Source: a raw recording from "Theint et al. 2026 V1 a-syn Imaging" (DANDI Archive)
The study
Lewy body dementias involve alpha-synuclein aggregates in cortical neurons and impaired visual perception. The authors injected primary visual cortex (V1) of Thy1-jRGECO1a mice with alpha-synuclein pre-formed fibrils, which seed aggregates, or a control solution, and imaged the awake mice through a cranial window over the following months.

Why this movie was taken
It is one of many recordings of spontaneous or visually evoked activity, not chosen for what it shows. The awake, head-fixed mouse faces a black screen, 5 months after injection; the file does not say which injection it got. The field is in upper layers of V1. jRGECO1a is a red calcium indicator that brightens in neurons and their processes when they fire; it does not report aggregates. Left: fluorescence, fixed contrast. Right: rise above baseline (dF/F against each pixel's 30th percentile in the clip), black 0% to white +60%, smoothed; faint flickering grain is photon noise. Pixels 1.1 µm. The clip is a 59.6 s excerpt, 150 frames about 0.4 s apart, each averaging 4 raw frames (10 Hz), so fast events are blurred. Frames are rigidly aligned; motion in depth and bleaching are uncorrected.

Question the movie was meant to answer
Which cells or processes, if any, change in fluorescence without a visual stimulus, when, and how often?

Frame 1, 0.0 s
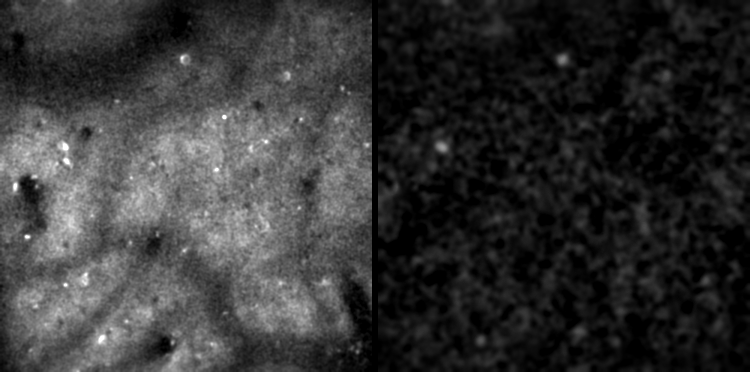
Excitatory neurons in upper V1 express jRGECO1a under Thy1. When a cell fires, calcium enters through voltage-gated channels, binds the sensor's calmodulin domain and brightens it, a signal that typically outlasts the spikes by hundreds of milliseconds. Here the sensor mostly fills neuropil, the felt of dendrites and axons that includes apical tufts of deeper pyramidal cells. Only a few ring-shaped profiles stand out, probably somata whose nuclei exclude the sensor. The dark bands and holes are probably blood vessels, which lack sensor and shadow the tissue below. The compact bright spots could be processes, small cell parts or autofluorescent deposits such as lipofuscin; only those whose signal rises and falls can be credited with calcium activity.

With no stimulus, any firing must come from recurrent, thalamic or long-range input, often tied to arousal and movement in awake mice. Seeded alpha-synuclein could alter that balance, but this animal's injection is unknown.

The network is now mostly quiet: neuropil dF/F stays near baseline, with no coordinated rise. The ring-shaped cell in the upper field and a bright body in the cluster above the dark vessel-like gap are modestly elevated, perhaps with calcium left from earlier firing, though one frame cannot separate that from a shift in depth.

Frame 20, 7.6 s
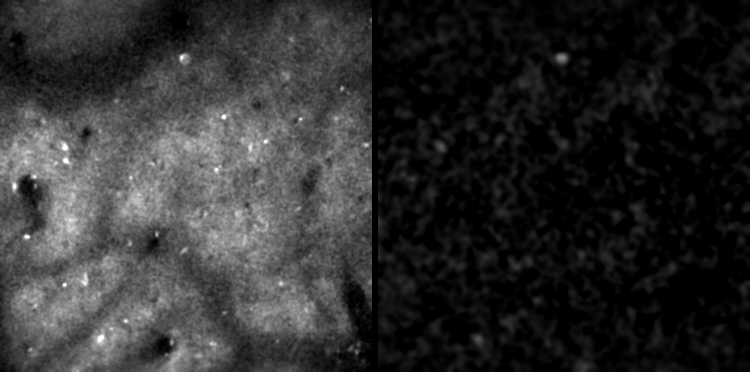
The upper ring-shaped cell probably fires in separate bouts, and the cluster's upper body rises with it, so the two may share input. The ring's jRGECO1a signal peaks at 0.4 s, reaches baseline by 1.2 s, returns for one sample at 2.4 s, is down again by 3.6 s, then climbs to about 40% above its surround at 4.4 s and has mostly gone by 5.2 s. It is up again from 7.2 s. The cluster body is raised at 0.4, 2.4, 4.4 and 7.2 to 7.6 s too. Falls within one or two samples suit this sensor: in other Thy1-jRGECO1a mice it lost half its signal in 0.11 to 0.18 s after visual responses [PMC6181368].

Other cells fire out of step. A second ring-shaped cell, to the right of the first, is raised near 3.2 to 3.6 s, when the first is quiet, and a ring-shaped soma in the lower right rises at 4.8 to 5.2 s as the first fades.

Neuropil fluctuates together across the field and drops about 7% at 7.2 s. Compact bright spots barely dim and fine structure stays the same, so this is probably less calcium across many processes rather than tissue leaving focus.

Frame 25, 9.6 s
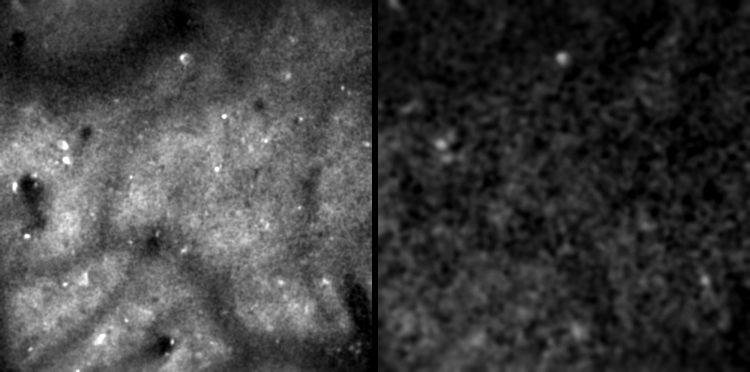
Neuropil is beginning a broad rise, strongest in the lower field: at 9.2 s the lower third is up about 4% and the upper field hardly at all, and by 9.6 s they reach about 10% and 5%. Many dendrites and axons are probably receiving shared input, perhaps arousal-related. The vessel bands brighten in proportion too, as expected if most of their faint signal comes from surrounding or shadowed neuropil.

The upper ring-shaped cell stays active throughout, peaking near 8.4 s at almost 40% above its surround and easing at 8.8 s without reaching baseline. The cluster's upper body stays up with it and its lower neighbour joins weakly at 9.6 s. A wedge-shaped body near the dark gap in the lower right also climbs gradually to 9.6 s, and a body beside the lower vessel-like hole is raised at 8.4 to 8.8 s. Several separated cells are therefore active at once, which suggests common drive. Fine structure begins to change slightly at 9.2 s, so a small brain movement may accompany the rise, but it is too small to create the signals of these cells.

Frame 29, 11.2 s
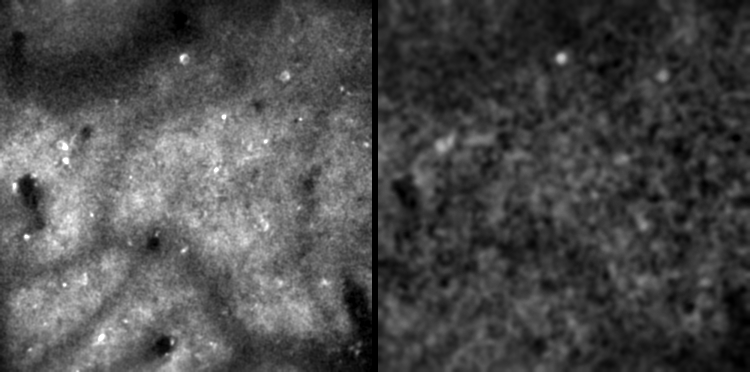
Neuropil across the whole field is in its largest rise so far. It stays 6 to 8% above its usual level from 9.6 to 10.8 s and reaches about 12% at 11.2 s, nearly equal in the upper, middle and lower field. Many processes probably gain calcium together; in quiet, awake mice V1 neuropil is known to fluctuate coherently over at least 200 µm [PMC5519560]. The left vessel-like hole darkens relative to its surround because it holds little sensor and does not share the rise. Fine structure changes slightly over this period, so a small brain movement probably accompanies it.

The second ring-shaped cell fires a short burst: its jRGECO1a signal appears at 10.0 s, peaks near 35% above its surround at 10.8 s and is much weaker by 11.2 s, as expected from repeated spikes followed by rapid clearance. The first ring eases at 10.0 to 10.4 s but stays active and is bright again by 10.8 s. A smaller ring-shaped cell in the right-central neuropil stays raised from about 10.4 s. At 11.2 s the cluster's upper body fills out from a bright spot into a small ring with a thin process, probably a soma and dendrite gaining calcium.

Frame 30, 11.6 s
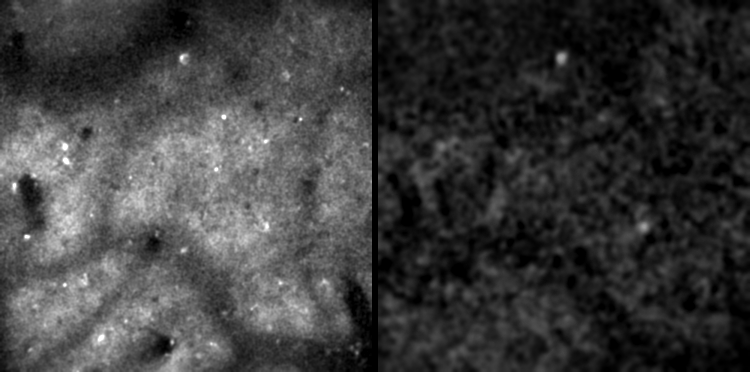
The shared neuropil event is subsiding: its signal halves, from about 12% to 6% above the usual level, across the whole field within 0.4 s. That speed fits calcium clearance. In other Thy1-jRGECO1a mice the sensor lost half its signal in under 0.2 s [PMC6181368], so movement is not needed to explain the fall. Paired light and dark streaks beside the vessel-like band show that the tissue also shifts slightly sideways, but by well under a micron, and the compact bright spots keep their sharpness. Movement and neuropil activation can occur together when an awake mouse stirs.

The upper ring-shaped cell stays clearly raised, so it is probably still firing. The second ring is back near baseline, its burst over. The cluster's upper body shrinks back toward its bright spot as its dF/F drops, probably because calcium leaves the cytoplasm around an inclusion that does not respond. The small ring-shaped cell in the right-central neuropil holds its signal while its surroundings dim, which points to its own continuing activity rather than to focus.

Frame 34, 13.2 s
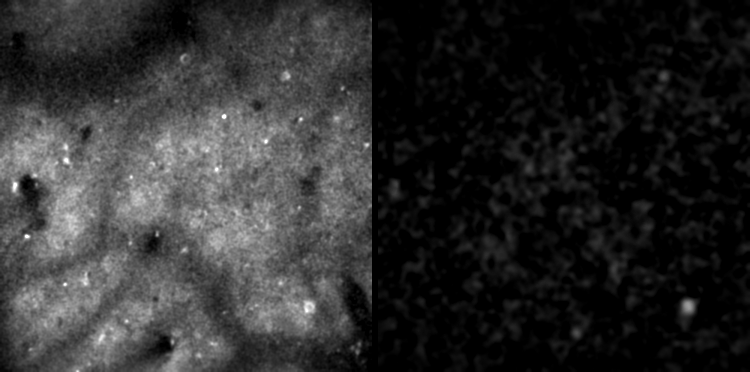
A ring-shaped soma in the lower right, the one that brightened near 5.2 s, fires its strongest burst so far. Its jRGECO1a signal appears at 12.4 s, peaks at 12.8 s about 40% above its surround and is only slightly lower by 13.2 s, while neuropil across the field sinks. A local rise against a falling background fits spike-driven calcium entry. Because this sensor decays within a few tenths of a second, the signal remaining at 13.2 s suggests that spikes are still arriving.

The upper ring-shaped cell goes the other way, halving by 12.0 s and reaching baseline by 12.8 s. Its thin ring is still visible at 13.2 s, so it has cleared its calcium rather than left focus. The second ring-shaped cell brightens again at 12.4 to 12.8 s, starting in the same sample as the lower-right soma, then fades. That may be common input to these two, or coincidence. The right-central cell, raised since about 10.4 s, fades by 12.8 s. Neuropil, only 3% above its usual level at 12.8 s, is at or just below it by 13.2 s, so activity is passing back to individual cells after the shared event.

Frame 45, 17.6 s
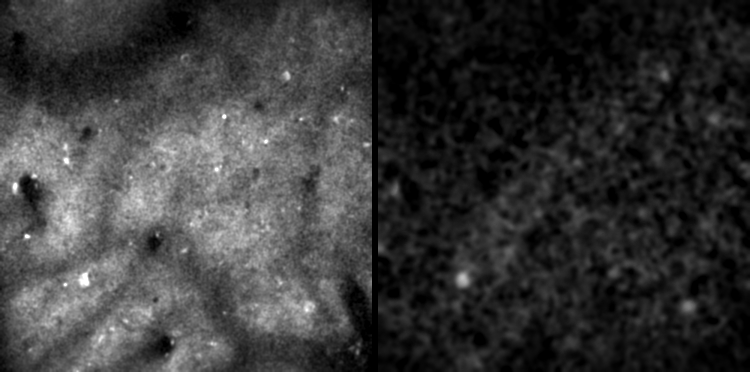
Activity is sparse again, and a small body in the lower left now dominates. It is near baseline until 16.8 s, then rises at 17.2 s and reaches about 20% above its surround at 17.6 s. It looks slim when quiet because a bright inclusion stands out; as calcium rises, the cytoplasm beside it fills in and the body looks broader, with a thin process leaving one end. A bright spot next to it does not change, which argues against movement in depth. The body is therefore probably a soma firing spikes.

The lower-right ring-shaped soma drops by 13.6 s but stays partly raised, with further bouts at 14.8 s and from 16.4 s, so it probably never falls fully silent. A cell near the right edge of the field fires at 16.4 to 16.8 s, its first clear bout. The body beside the left vessel-like hole is raised at 13.6 s and again at 14.8 to 15.2 s, even as neuropil sinks. The right-central ring-shaped cell brightens for one sample at 14.0 s, which this fast sensor can show after a brief burst. Neuropil recovers by 16.0 s to a few percent above its usual level without a larger event. The upper ring-shaped cell is at its dimmest.

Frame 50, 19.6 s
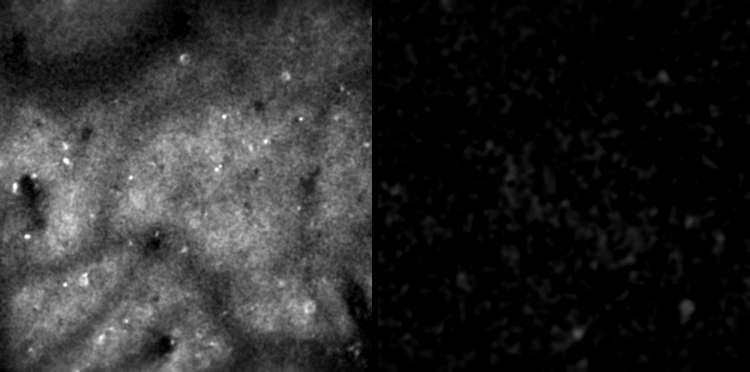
The lower-left body's brightening looks like a short spike burst. Its jRGECO1a signal peaks at 17.6 to 18.0 s, halves by 18.4 s and is at baseline by 18.8 s, and the body becomes slim again as its cytoplasm dims around the bright inclusion. That is ordinary clearance for this sensor, which in other Thy1 mice lost half its signal in under 0.2 s [PMC6181368]. The bright spot beside the body is unchanged, so focus did not move enough to explain it.

The lower-right ring-shaped soma keeps firing: it is about 27% above its surround through 18.4 s and still 15 to 20% at 19.2 to 19.6 s. So slow a decline, with so fast a sensor, means spikes probably continue. The second ring-shaped cell is raised from 17.6 to 18.8 s and the right-edge cell again at 18.4 s. The upper ring-shaped cell is at its dimmest near 17.6 to 18.4 s, then recovers only to its resting brightness, so it has not fired.

Neuropil lifts by about 5% at 18.4 s and falls over the next 1.2 s to slightly below its usual level. That is a small, shared fluctuation, probably in input to many processes.

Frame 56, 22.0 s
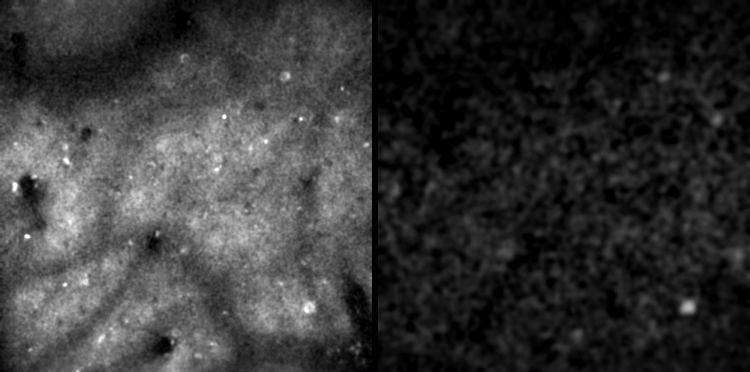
The lower-right ring-shaped soma fires a new, longer burst. Its jRGECO1a signal is low at 20.0 to 20.4 s, about 20% above its surround by 21.2 s, and nearly 35% by 22.0 s, as expected if the rate of spikes climbs faster than the cell clears calcium. The ring becomes brighter without changing outline and nearby bright spots stay the same, so the increase is calcium, not focus.

By 22.0 s the upper ring-shaped cell has dimmed below its resting brightness while the second ring-shaped cell and the right-edge cell brighten modestly. The first ring and this second group tend to be active at different times, which could reflect separate inputs or mutual suppression through inhibitory neurons; the movie cannot tell these apart.

Neuropil is at a low point at 20.0 s, about 5% under its usual level, then rises steadily to about 3% above it by 22.0 s. Compact bright spots keep nearly all of their brightness at the low, so the change is probably in neuropil calcium. A rise over two seconds fits slowly growing shared input, though it is too small to count as a network event.

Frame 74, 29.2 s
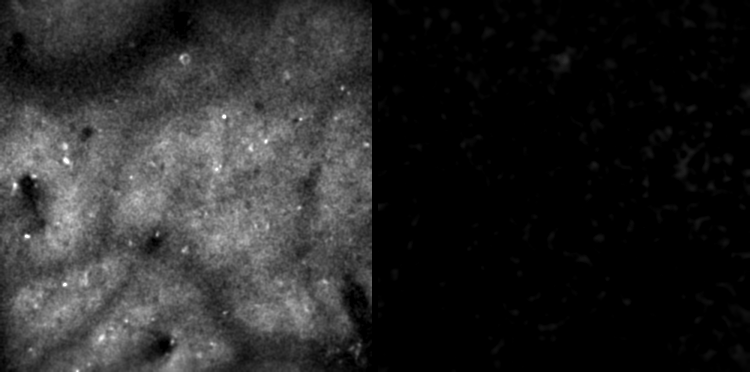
Several separated cells are active together from 24.8 to 25.6 s, along with neuropil across the field, the best candidate for shared input since the event near 11 s. The upper ring-shaped cell and the cluster's upper body rise together by about 20% relative to their surrounds at 25.2 s; the second ring, the lower-right ring-shaped soma and the wedge-shaped body near the lower-right gap are raised too, and neuropil climbs to about 7% above its usual level at 25.6 s. Most of it is gone by 26.4 s, as this sensor's quick decay allows. The cluster's upper body fills out into a small ring at 25.2 to 25.6 s while nearby spots stay the same, so its soma is probably gaining calcium.

Before this, the lower-right soma's long burst peaks at 22.4 s and fades over about 1.2 s, slowly enough that firing probably tapers rather than stops. Afterwards the second ring fires again at 27.2 s. At 28.0 s the upper ring, the cluster's upper body and the body beside the left vessel-like hole rise briefly, without a neuropil lift.

By 29.2 s neuropil is 5% low everywhere. Bright spots stay in place and in focus, which favours a brief fall in shared neuropil activity over movement in depth.

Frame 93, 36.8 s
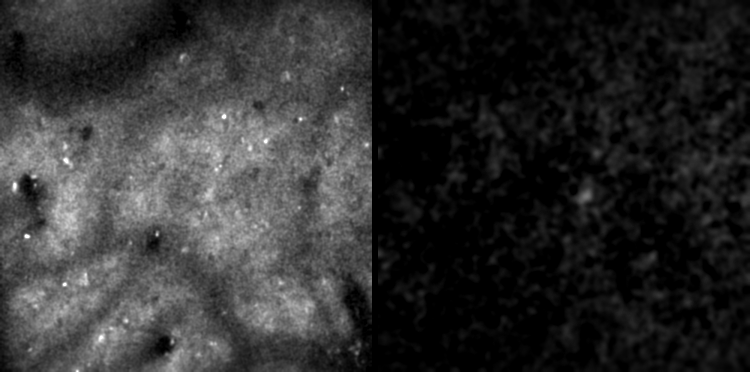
Individual cells keep firing sparsely, with no repeat of the shared episode near 25.6 s. The upper ring-shaped cell is the most active, with bouts at 30.0 to 30.4, 32.4 to 32.8 and 35.2 to 35.6 s, each about 25 to 30% above its surround and gone within about 0.4 to 0.8 s. The cluster's upper body rises with it in the last two bouts, a coupling seen since the start that suggests common input.

The second ring fires between those bouts, at 34.4 to 34.8 s, when the first is quiet. Bright spots around both cells stay the same through the exchange, so it looks like two cells firing at different times, not one plane replacing another. The right-edge cell has short bouts at 30.8 and 32.0 s. A diffuse body in the central neuropil, perhaps a soma just out of focus or a patch of dendrites, is raised at 30.4 s, weakly at 33.6 s and more strongly now.

Neuropil dips by 5 to 7% at 29.2 to 29.6, 31.6 and 36.4 s, and recovers within a sample each time. Bright spots barely dim and the image keeps its structure, so these dips are probably brief falls in shared neuropil activity, though their cause is not recorded.

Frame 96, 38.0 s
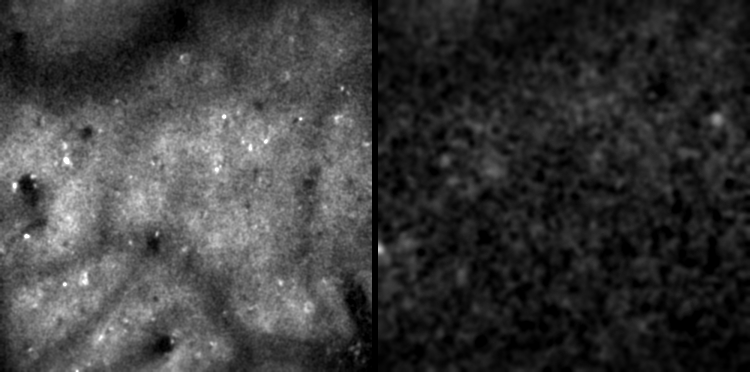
A cell near the right edge of the field becomes the most active element. Its jRGECO1a signal is low at 37.2 s, about 14% above its surround at 37.6 s and 22% at 38.0 s, a climb that fits repeated spikes adding calcium faster than the cell clears it. A fixed bright spot to its left does not change, so the rise is not a shift in depth. It is probably the same cell that fired near 16.8 and 32.0 s. A second body, cut by the left edge, also brightens at 38.0 s, which could mean shared input, though sideways movement at the edge could contribute.

The diffuse central body loses half of its signal between 36.8 and 37.2 s and the rest by 37.6 s, while the field as a whole stays level. That is easily fast enough for this sensor, so its rise probably was local calcium entry.

Neuropil rises by 38.0 s, most in the upper field, about 8%, and least in the lower field, about 3%. An unequal rise of this kind fits input arriving more strongly in one part of the field; the faint vessel-shadowed area shares it because its signal also comes largely from neuropil.

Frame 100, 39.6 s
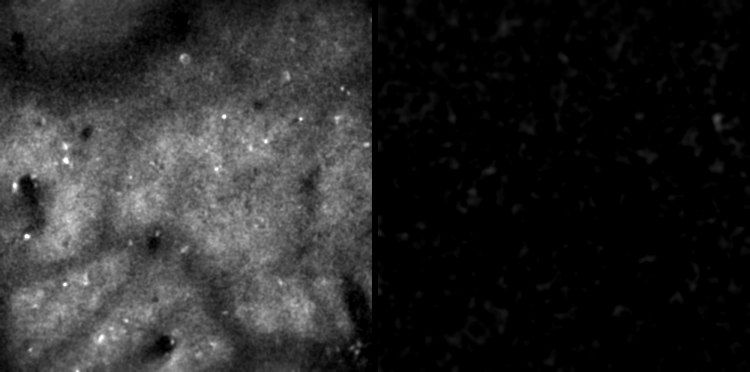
The right-edge cell fires its strongest burst so far. Its jRGECO1a signal, first seen at 37.6 s, holds through 38.4 s, jumps to nearly 40% above its surround at 38.8 s and stays strong at 39.2 s while neuropil dims, as expected if further spikes add calcium faster than the cell clears it. The second ring-shaped cell and the lower-right ring-shaped soma also rise at 38.8 s; the soma is already fading by 39.2 s, while the second ring holds. Near-simultaneous onset in three separated cells could mean shared input. The body at the left edge rises first, peaks at 38.4 s, and fades by 39.2 s.

Neuropil activity is regional here. At 38.8 s the upper field is about 9% above its usual level while the lower field has already fallen slightly below, so the fall reaches the lower field first. By 39.6 s all parts are 3 to 5% low. Such a staggered decline is hard to produce with a single change in focus or laser power, and bright spots stay sharp throughout.

By 39.6 s the soma and second ring are near baseline and the right-edge cell is at less than half its peak, compatible with clearance after firing ends.

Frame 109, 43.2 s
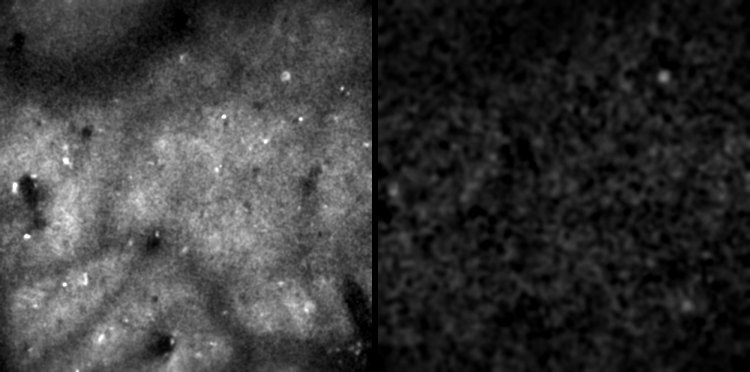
The two upper ring-shaped cells take turns again, each probably firing briefly. The first ring's jRGECO1a signal is raised at 40.8 s for a single sample, about 20% above its surround, and is back at baseline by 41.2 s, before neuropil falls. The second ring is near its resting level at 42.4 s, then rises to about 21% at 42.8 s and 25% at 43.2 s, with weaker signals in the lower-right ring-shaped soma and the body beside the left vessel-like hole. These three tend to rise together and the first ring tends not to join them, which may reflect different inputs. The first ring is at its dimmest meanwhile, with its outline still faintly visible.

Neuropil dips about 5% at 41.6 s for about a sample. Bright spots keep their brightness and the image keeps its structure, so this is probably a brief fall in neuropil calcium. It then climbs gradually from 42.0 s to about 5% above baseline fluctuation at 43.2 s, as weak shared input would produce. The vessel-shadowed areas follow because much of their faint signal also comes from neuropil. The right-edge cell shows no further burst.

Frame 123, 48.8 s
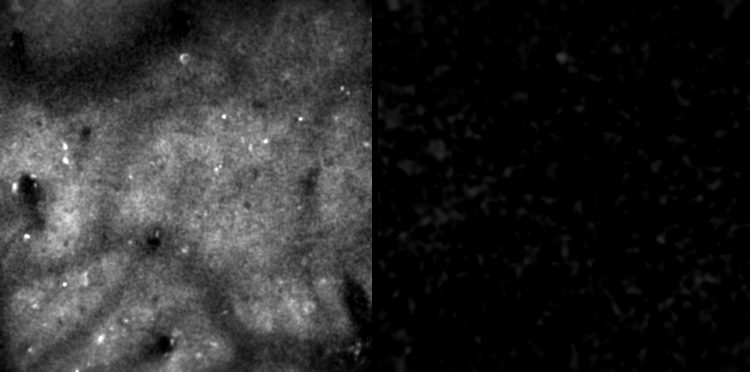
The body beside the left vessel-like hole and the right-edge cell both fire, while the upper field's neuropil has a brief shared rise. The left body's jRGECO1a signal strengthens from 43.6 s and stays raised to 46.4 s as neuropil dims, lifts and dims again, which favours local spiking. It looks broader when active because cytoplasm fills in beside its bright core. It is at baseline by 46.8 s.

The right-edge cell, the one that fired near 38.8 s, is quiet at 44.0 s, strongest at 45.2 s, about 33% above its surround, and mostly faded by 46.0 s. Neuropil reaches about 11% above its usual level in the upper field at 44.8 s, one sample before that peak, but only 2% in the lower field. The second ring-shaped cell follows, peaking at 45.6 s. The sequence suggests regional input that recruits cells nearby. The second ring returns weakly at 46.8 s; the lower-left body and the first ring brighten for one sample at 47.6 s.

By 48.8 s neuropil is about 4% low, the second ring is quiet and the first ring is in view. Bright spots are unchanged, so this is probably low neuropil activity rather than a shift of plane; bleaching is too slow to account for it.

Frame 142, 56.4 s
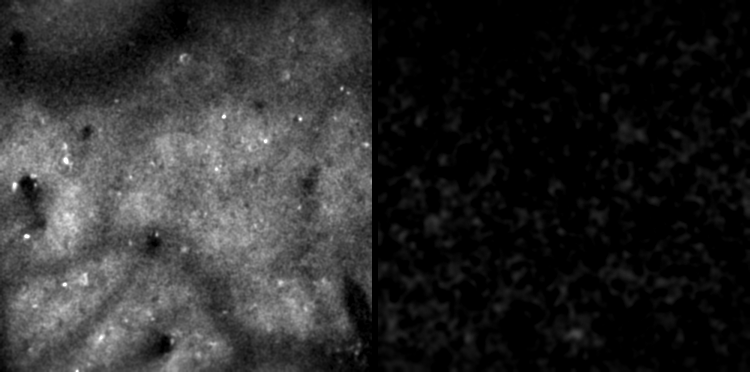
The upper ring-shaped cell fires three clear bouts, about 43% above its surround at 50.0 s, 28% at 53.6 s and 46% at 55.2 s. The first dies away over about a second, the second lasts one sample, and the third builds from 54.8 s and ends by 56.4 s. Its outline stays in view between bouts and fixed bright spots nearby do not change, so calcium entry explains the differences better than focus.

The cluster's upper body rises with it at 50.0 to 50.4 s, about 12%, and more at 54.8 to 55.2 s, about 20%, while neuropil stays low. The wedge-shaped body near the lower-right gap joins in at 53.6 and 54.8 to 55.2 s. Recurring co-activity among these three, without a neuropil rise, suggests a small group of cells sharing input.

The lower-left body rises at 53.6 s in the same sample as the upper ring and is still raised at 54.0 s; it returns at 55.2 s. The body beside the left vessel-like hole is raised from 53.6 to 54.4 s. The second ring brightens for one sample at 52.8 s, when the first is dim. By 56.4 s most cells are back at baseline, as expected from quick clearance once spiking stops.

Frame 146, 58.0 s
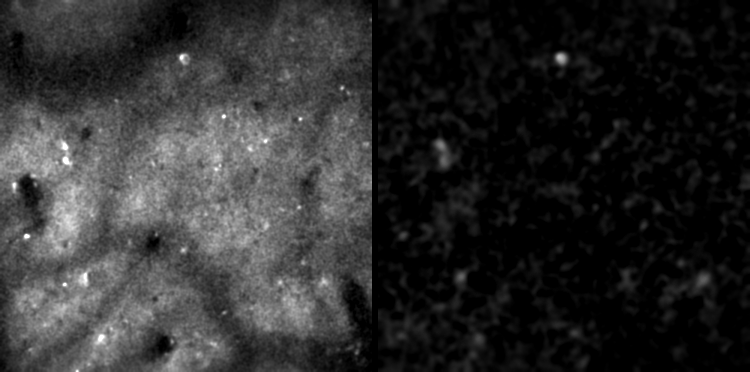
The upper ring-shaped cell starts another firing bout, and several bodies rise with it. The ring's outline is visible but dim from 56.4 to 57.6 s, then its jRGECO1a signal jumps to about 33% above its surround by 58.0 s. A bright spot below it is constant throughout, so spikes letting calcium in explain the jump better than a return to focus.

The cluster's upper body rises in the same sample, about 16%, as does the wedge-shaped body near the lower-right gap, about 18%; both have risen with the ring before, near 55.2 s. The cluster's lower body flickers up at 57.2 s, weakens at 57.6 s and returns with its neighbour. Shared input to a small group is therefore likely.

The lower-left body peaks earlier, at 57.2 s, and stays moderately raised, and a body beside the lower vessel-like hole is also active around 57.2 to 57.6 s. The second ring brightens weakly at 57.6 s and is quiet by 58.0 s, again when the first is starting. Fine structure begins to change a little from 57.6 s, so a small brain movement may accompany these events. Neuropil's slight lift at 57.2 s has gone by 58.0 s, so no broad event accompanies these cells.

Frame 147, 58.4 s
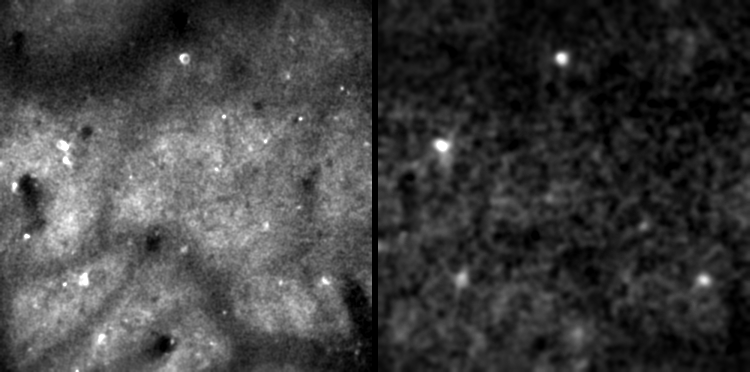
A scattered group of cells now brightens together, with neuropil rising too, the strongest shared episode since 25.6 s. The upper ring-shaped cell reaches about 45% above its surround, the cluster's upper body 25% and the wedge-shaped body near the lower-right gap 33%; the lower-left body and the body at the left edge rise as well. The ring-shaped lower-right soma, by contrast, stays quiet. Common excitatory drive could make such scattered cells spike within one 0.4 s sample, and the same three strongest cells rose together at 58.0 s and near 55.2 s.

The cluster's upper body swells from a bright spot into a small filled ring, and the lower-left body from a slim profile into a broader one. Fixed spots beside both keep their size, so the added area is probably cytoplasm filling with calcium around an inclusion. A faint streak from the cluster body may be a dendrite gaining calcium as well. The cluster's lower body rises much less.

Neuropil climbs to about 7% above its usual level, more in the lower field, 9%, than the upper, 5%. This is more than flicker, so many processes probably receive the same input. A slight movement also occurs but is too small to create the cell signals.

